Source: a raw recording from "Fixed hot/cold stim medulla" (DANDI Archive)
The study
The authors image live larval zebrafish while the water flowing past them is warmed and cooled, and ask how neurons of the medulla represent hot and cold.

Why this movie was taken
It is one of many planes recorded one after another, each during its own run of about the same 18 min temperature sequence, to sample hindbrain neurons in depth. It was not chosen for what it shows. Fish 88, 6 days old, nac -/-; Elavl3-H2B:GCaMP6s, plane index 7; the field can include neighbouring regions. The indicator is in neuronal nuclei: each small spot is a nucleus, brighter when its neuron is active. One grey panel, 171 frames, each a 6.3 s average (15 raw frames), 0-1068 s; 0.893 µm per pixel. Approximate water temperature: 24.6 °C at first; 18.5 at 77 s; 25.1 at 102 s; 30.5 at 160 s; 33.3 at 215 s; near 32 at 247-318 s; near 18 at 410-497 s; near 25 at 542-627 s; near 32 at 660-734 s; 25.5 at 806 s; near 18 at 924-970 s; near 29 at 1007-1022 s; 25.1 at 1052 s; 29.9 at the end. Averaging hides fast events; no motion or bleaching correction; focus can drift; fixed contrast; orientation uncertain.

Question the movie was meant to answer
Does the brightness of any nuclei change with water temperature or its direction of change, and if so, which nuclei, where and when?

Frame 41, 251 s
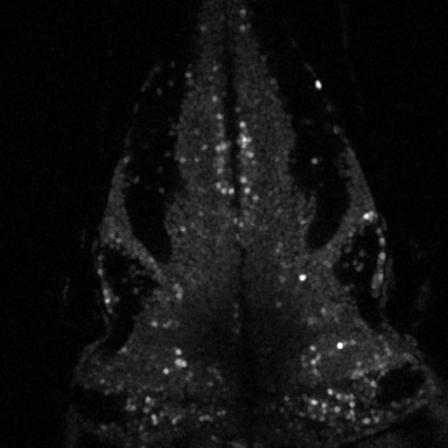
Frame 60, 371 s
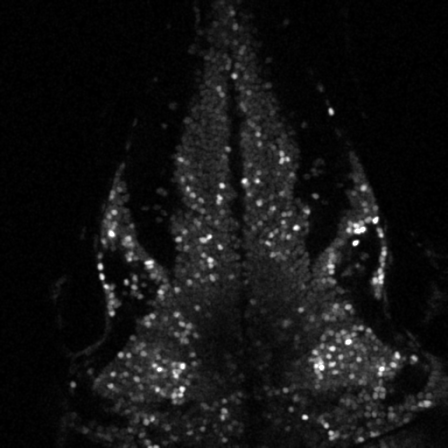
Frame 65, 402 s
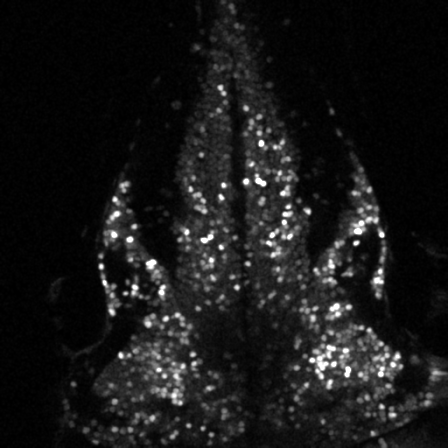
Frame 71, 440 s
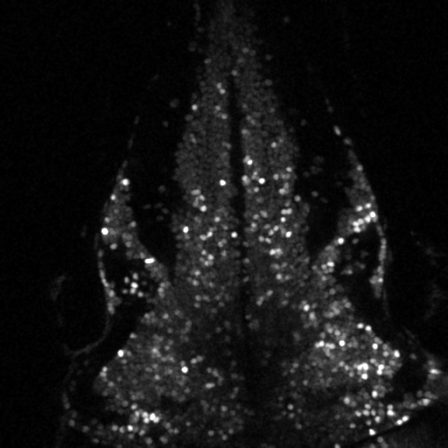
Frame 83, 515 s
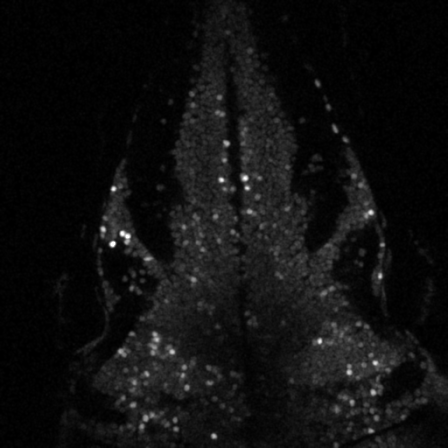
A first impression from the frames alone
An isolated lateral nucleus may carry sustained warmth, holding through both 32 °C plateaus. Seen: this spot is among the brightest in the caudal field at 239-333 s and again at 666-760 s. It is moderate just after rewarming (about 113-151 s and 993-1011 s), and weak or absent in the cold periods and in steady 25 °C at 578-609 s. Most warm-linked cells in this movie fade within a plateau, but this one stays on throughout, and the notes never mention it. Known: Elavl3 labels neurons, so a nucleus this far outside the slabs could be a displaced hindbrain neuron or a ganglion or peripheral sensory neuron. Inference: it may report temperature level rather than direction of change, possibly upstream of the medulla. Caution: tissue position also differs between warm and cold periods, so the cell may partly leave focus.

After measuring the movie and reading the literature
A brainstem-edge neuron stays on in warm water
One nerve cell at the outer edge of one baby zebrafish's hindbrain stayed bright through two of two spells of 32 °C water and was mostly much dimmer at about 25 °C in the same focus, but its brightness also depended on recent history, and its darkness in the cold cannot be separated from the tissue moving out of focus.

The tests this claim needs most cannot be run: a z-stack, the plane above, a tissue marker and a behavioural record. Darkness at 18 °C is therefore not evidence of tuning, and cell identity is unknown.

What is seen is one nucleus in one fish, bright through 2 of 2 holds at 32 °C (means 201 and 154), 32 and 18 in two 25 °C periods and 3-4 at 18 °C. Among 96 nuclei bright in the first hold, 3 stayed above 35% of their maximum throughout both holds and this one did so most strongly; 75 of 96 kept at least 80% of their early brightness in the first hold, so persistence within it is common. The display clips 24 frames, hence flatness is untested.

Focus is the main danger. Tissue shifts by up to 6 pixels and in cold the plane deepens toward a level where the target is nearly dark. In matched frames the medians are still 24 at about 25 °C and 198 at 32 °C, with an adjacent dim nucleus unchanged. These frames are few episodes: two warm, three near 25 °C, and the single matched frame at 25.5 °C reads 100. Among deep frames brightness also follows temperature, on a coarse depth index.

It is not a clean thermometer. About 29 °C gives 27, 57 or 172 depending on history; it fires on rewarming to 25 °C, dips after some warming steps and flickers at constant 25 °C. A warm bias with tonic and history-dependent parts is the best summary; level, integration and arousal are not separated.

A probably different margin nucleus in the next plane, in a separate run, resembles it (r 0.84) and is its best match among 92 nuclei after removing temperature, shift and depth (0.47). In reverse the match is not exclusive: 5 of 90 plane-7 nuclei match that cell as well or better, 2 of 90 after the full correction. Planes 5 and 0 and two other fish gave no counterpart, at unmatched depths.

Projection did not make the spot: these are single-plane averages. But 6.3 s averaging can blend bursts into apparent steadiness, and clipping and uncorrected movement shape the trace.

The chain looks like the medulla's lateral edge, so a central neuron is the better inference. The dataset's paper was not found (a check and searches). The nearest paper opened, PMC10310322, already sorts level, rate and acceleration cells, its level type being cold-excited. What is left as new is one minute-scale warm example at the margin.

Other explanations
1. Focus drift. Shown in part: the plane deepens in cold, and near the target's coordinates in plane 8 there is about 14 versus 200. The 18 °C darkness and part of the fall at 340-400 s may be loss of focus. Against it as the whole account: matched contrast and neighbour, and ordering by temperature among deep frames, though the index is coarse. Whole account about 12%; contributor in cold about 80%.

2. History, adaptation, slow integration or arousal/motor state as the main variable rather than level. For: troughs, phasic rewarming, flicker, one matched 25.5 °C frame at 100. Against: on throughout both 32 °C spells. No behaviour supplied. About 45%.

3. Peripheral or ganglion neuron. For: isolated. Against: it lies on the chain continuous with the medulla's edge. No marker. About 15%.

4. Non-neuronal or direct thermal effect on the indicator. Against: chain nuclei b and c have other time courses. About 3%.

5. The plane-8 cell is the same nucleus. Against: about 27 px apart with a plane offset of 1-2 px. About 10%. Also unresolved: plane-7 chain b lies near the plane-8 cell's coordinates but does not follow it (r 0.02). Either these are two cells or focus shapes one of the traces, so the plane-8 cell's own tuning is less secure than the target's.

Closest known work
PMC10310322 (eLife 2023, MINE; opened). Same: H2B:GCaMP6s larvae, plane-by-plane two-photon imaging, temperature receptive fields sorted into absolute-temperature, rate and acceleration types. Its absolute-temperature cluster 12 is cold-excited (mainly hind- and midbrain); cluster 3 computes rate of heating in hindbrain. It cites earlier rate-computing and temperature-integrating neurons, and used scan stabilisation because heating expands the preparation. Differs: laser heat 22-30 °C with random waves and 10 s histories, no minute-long 32 °C hold and no 18 °C; the passages read give no warm-level neuron at the medulla's lateral margin. Left as new: the place (margin) and the minute-long warm hold of one nucleus. From memory, not opened: Haesemeyer et al. 2018 on sustained and transient heat-ON hindbrain types; a lead only.

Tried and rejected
- Focus alone: rejected for 25 versus 32 °C, not for 18 °C.
- Rate-of-change coding: overall rho -0.03, but local transients remain.
- 'Most warm-linked nuclei fade': not supported in plateau 1.
- Medial strip as another warm-level group in plane 7: 16 nuclei, 67 and 71 late in the plateaus but 83 at 25 °C. In plane 8, about six near-midline nuclei do pass the warm rule, so warm-sustained cells are not confined to the margin.
- Margin-specific shared shape: not supported in the reverse direction.
- Mirror cell on the other side: none seen.
- Fish 91 left margin: active, none warm-selective.
- Tests that cannot be run: plane 6, z-stack, ganglion marker, behaviour, 2.4 Hz raw frames.
- First tracking script failed, rewritten.

